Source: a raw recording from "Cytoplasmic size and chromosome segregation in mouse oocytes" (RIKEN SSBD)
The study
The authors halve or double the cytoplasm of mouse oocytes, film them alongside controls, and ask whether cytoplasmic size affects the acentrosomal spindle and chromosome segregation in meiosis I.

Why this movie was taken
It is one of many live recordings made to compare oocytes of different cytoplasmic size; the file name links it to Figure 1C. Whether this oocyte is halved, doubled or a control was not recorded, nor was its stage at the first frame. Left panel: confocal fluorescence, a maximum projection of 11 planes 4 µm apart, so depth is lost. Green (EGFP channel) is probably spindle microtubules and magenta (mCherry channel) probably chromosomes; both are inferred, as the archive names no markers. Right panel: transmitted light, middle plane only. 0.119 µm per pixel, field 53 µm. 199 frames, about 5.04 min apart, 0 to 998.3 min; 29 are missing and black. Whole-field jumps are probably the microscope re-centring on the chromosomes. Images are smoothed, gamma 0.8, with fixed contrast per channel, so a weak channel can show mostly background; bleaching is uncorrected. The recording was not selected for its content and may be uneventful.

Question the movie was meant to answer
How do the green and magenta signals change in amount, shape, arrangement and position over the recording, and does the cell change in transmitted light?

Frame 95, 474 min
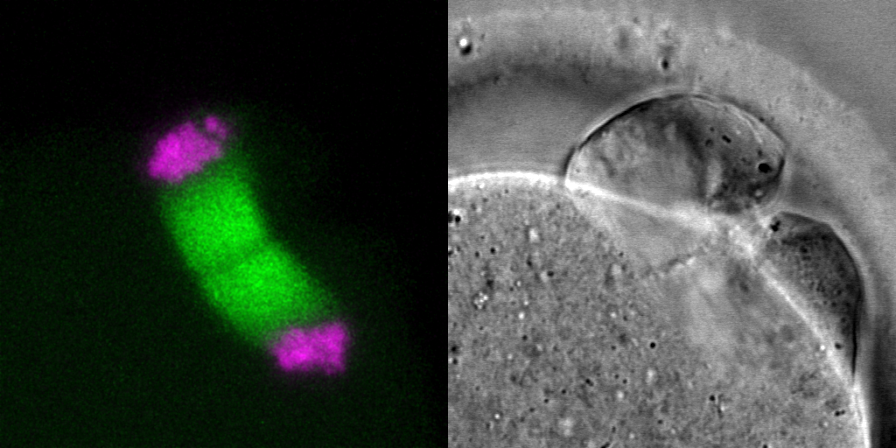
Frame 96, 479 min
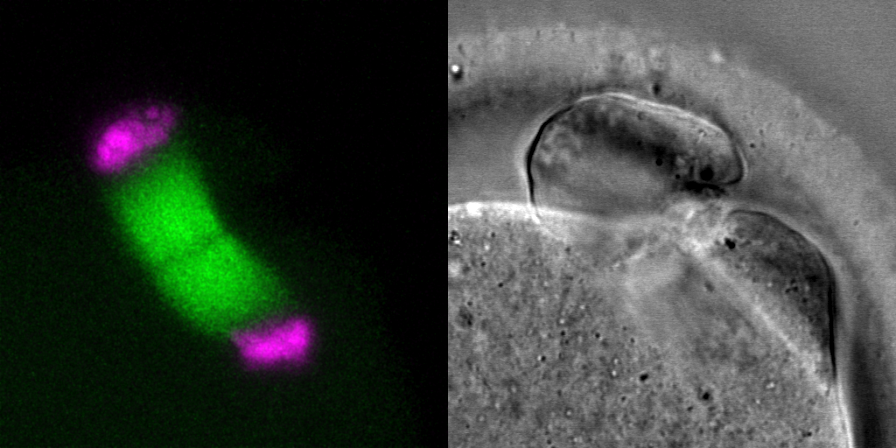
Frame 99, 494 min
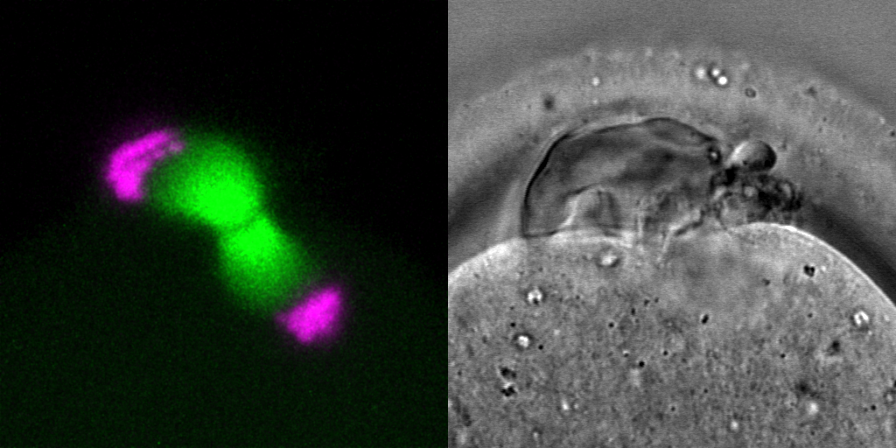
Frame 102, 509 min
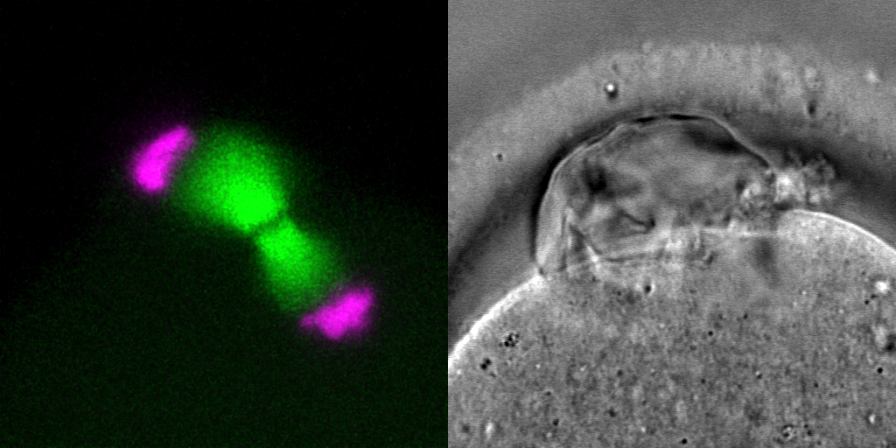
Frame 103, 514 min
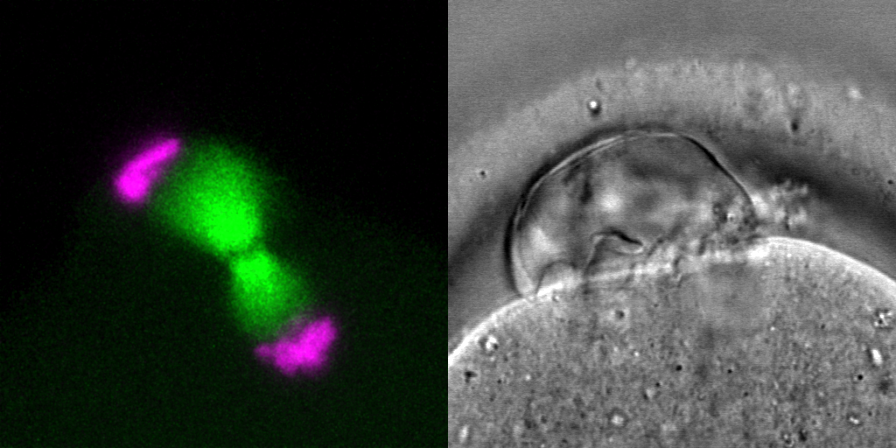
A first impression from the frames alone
Oocyte starts two polar bodies from a cortex-parallel meiosis I spindle, then keeps one. Seen: the spindle is still parallel to the cortex when its bivalents open (459 min). By 464 min the cortex has risen over both chromosome sets with a cleft facing the midzone. By 484 min the smaller protrusion is flat and the larger one persists. Known: most first spindles in mouse oocytes enter anaphase end-on, and chromatin Ran-GTP can induce cortical protrusion. Inference: the two sets compete, with a winner chosen within about 20 min, perhaps by small differences in chromosome-to-cortex distance, spindle tilt or shared cortical tension. This could be a route to one small polar body without complete spindle migration, and it could depend on cytoplasmic size.

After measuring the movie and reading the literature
Two polar-body bulges start, but only one survives
In one of four mouse egg cells filmed, and probably a second, the first division began with the spindle lying along the cell edge, the edge bulged near both ends, and within about 20 minutes one bulge was gone and the other became the polar body.

What could not be tested comes first: no size labels, no depth-resolved membrane, no actin, Ran or myosin signal, and no perturbation. So the mechanism and any link with cytoplasmic size are untested.

The event itself is clear in 1 of 4 oocytes. The spindle entered anaphase I lying along the cell edge, 1° from the local tangent in projection at frame 92. Five minutes later a cleft faced the midzone with the edge raised on both sides, and at frames 94-96 there were two separate lens-shaped protrusions. From points read by eye, the upper grew from 10.3 to 14.0 µm high and the lower shrank from 8.4 to 7.1 µm; at 97 the lower was gone.

Could projection or focus make this? The transmitted-light panel is one plane, and the field jumps between 96 and 97. The projected green outline, covering 40 µm of depth, shows two lobes at 94-96 and one at 97, so one bulge cut twice is unlikely. It does not show the cleft at 93, and a line profile did not separate 96 from 97.

The upper chromosome set approached the projected outline and ended in the polar body. The lower stayed about 10-12 µm away and ended inside the oocyte, 14.6 µm deep by 104. That outline misses part of the dim bulges. The losing bulge was not entered by chromosomes, so 'two polar bodies' overstates it. I did not demonstrate rotation: the chromosome axis stayed 2-20° from a fitted tangent that the polar body distorts.

L38, equally parallel at the start, is a likely repeat: a broad shoulder over the inner set rounds off beside the polar body within about 10 min. The other two spindles are tilted and cannot decide.

The best explanation, about 65%, is the instability described for meiosis II, where two protrusions form and the one over the internalised set collapses, with the expelled set tending to begin nearer the cortex. Here the winner was 2 µm nearer at 93, but in one projected cell after bulging began; in L38 the two sets were nearly equal. The main rival is cytoplasm pushed up beside the furrow.

In meiosis I, cortical non-perpendicular spindles that still divide asymmetrically are already reported, with two empty protrusions named only for meiosis II. What is left is paired bulges in meiosis I. An older cited paper was not opened, and the source's full text was unavailable. A new case of a known kind.

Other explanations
1. Furrow-only: the cleft pushes cytoplasm up on both sides and the losing bulge is the furrow shoulder, not chromatin-induced. For: kept chromosomes lie outside it, it adjoins the cleft, and nothing molecular was imaged. Against: a 7-8 µm high lens with its own inner boundary, which does not exclude it. About 27% as the whole explanation; it may also contribute to the main one.
2. One protrusion cut twice by the plane, or a focal change at 97. For: the field jumps between 96 and 97, frame 98 is missing, and the projected outline lacks the cleft at 93. Against: two lobes in the 40 µm projection at 94-96 and one at 97. About 5%.
3. Unspecific blebbing, or damage from micromanipulation. For: the losing lens is dim, and L38 has a midzone bleb. Against: one bulge near each set, timed to anaphase. About 3%.
4. Spliced frames: 92-97 are continuous in content. Negligible.

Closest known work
Nearest by event: PMC8448345 (opened), mouse meiosis II. At anaphase the cortex over the central spindle invaginates and two protrusions form, one above each DNA cluster; the spindle rotates and the protrusion over the internalised cluster collapses. The expelled cluster tended to be nearer the cortex beforehand (76.4% of the distribution). It credits Maro and colleagues with the original description and cites Wang and colleagues (neither opened). Same visible sequence; differs in being meiosis II, with 3D tracking.
Nearest by stage: PMC6168559 (opened), mouse meiosis I. Most spindles enter anaphase perpendicular, but non-perpendicular cortical ones occur in untreated oocytes, furrow early and on one side (n = 11, near-symmetrical), or anchor one pole, protrude and divide asymmetrically (n = 13, Fig 8f). It calls two empty protrusions a meiosis II feature. It cites work on a parallel metaphase I spindle rotating after anaphase (its ref 16, Elbaz 2010, not opened).
PMC3179692 (opened): meiosis II, cap protrusion plus unilateral furrow.
PMC3690527 (opened): Cdc42; passages read show no paired first-division bulges.
PMC7341875 (opened): wide bulges and unilateral ingression in Nampt-depleted meiosis I.
Left as new: paired bulges with loss of one in meiosis I, in 1 clear oocyte and 1 likely.

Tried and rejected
Section or focus artefact: made unlikely for 94-96 by the projected outline, not fully excluded for 93 and 97.
Convex-hull notch area: fails as a bulge count. It is 7.8 µm² at 93, 31.6 at 94 and 76.7 at 97, when one bulge remains.
Line profile across the losing bulge: does not separate 96 from 97; faint green tails off past the edge in both.
Spindle-to-cortex angle after 93: does not show rotation to perpendicular; the fitted tangent is unreliable once the polar body grows.
Chromosome clustering before anaphase only splits the plate, so no pre-bulge distance for either set exists.
The printed table was cut off after L38 frame 93; L16 (2013_12_19) and later L38 frames have no reported angles or distances.
L22 and 2013_12_19_L16: rounded profiles seen face-on, not countable either way.
Cytoplasmic size: not testable without labels.

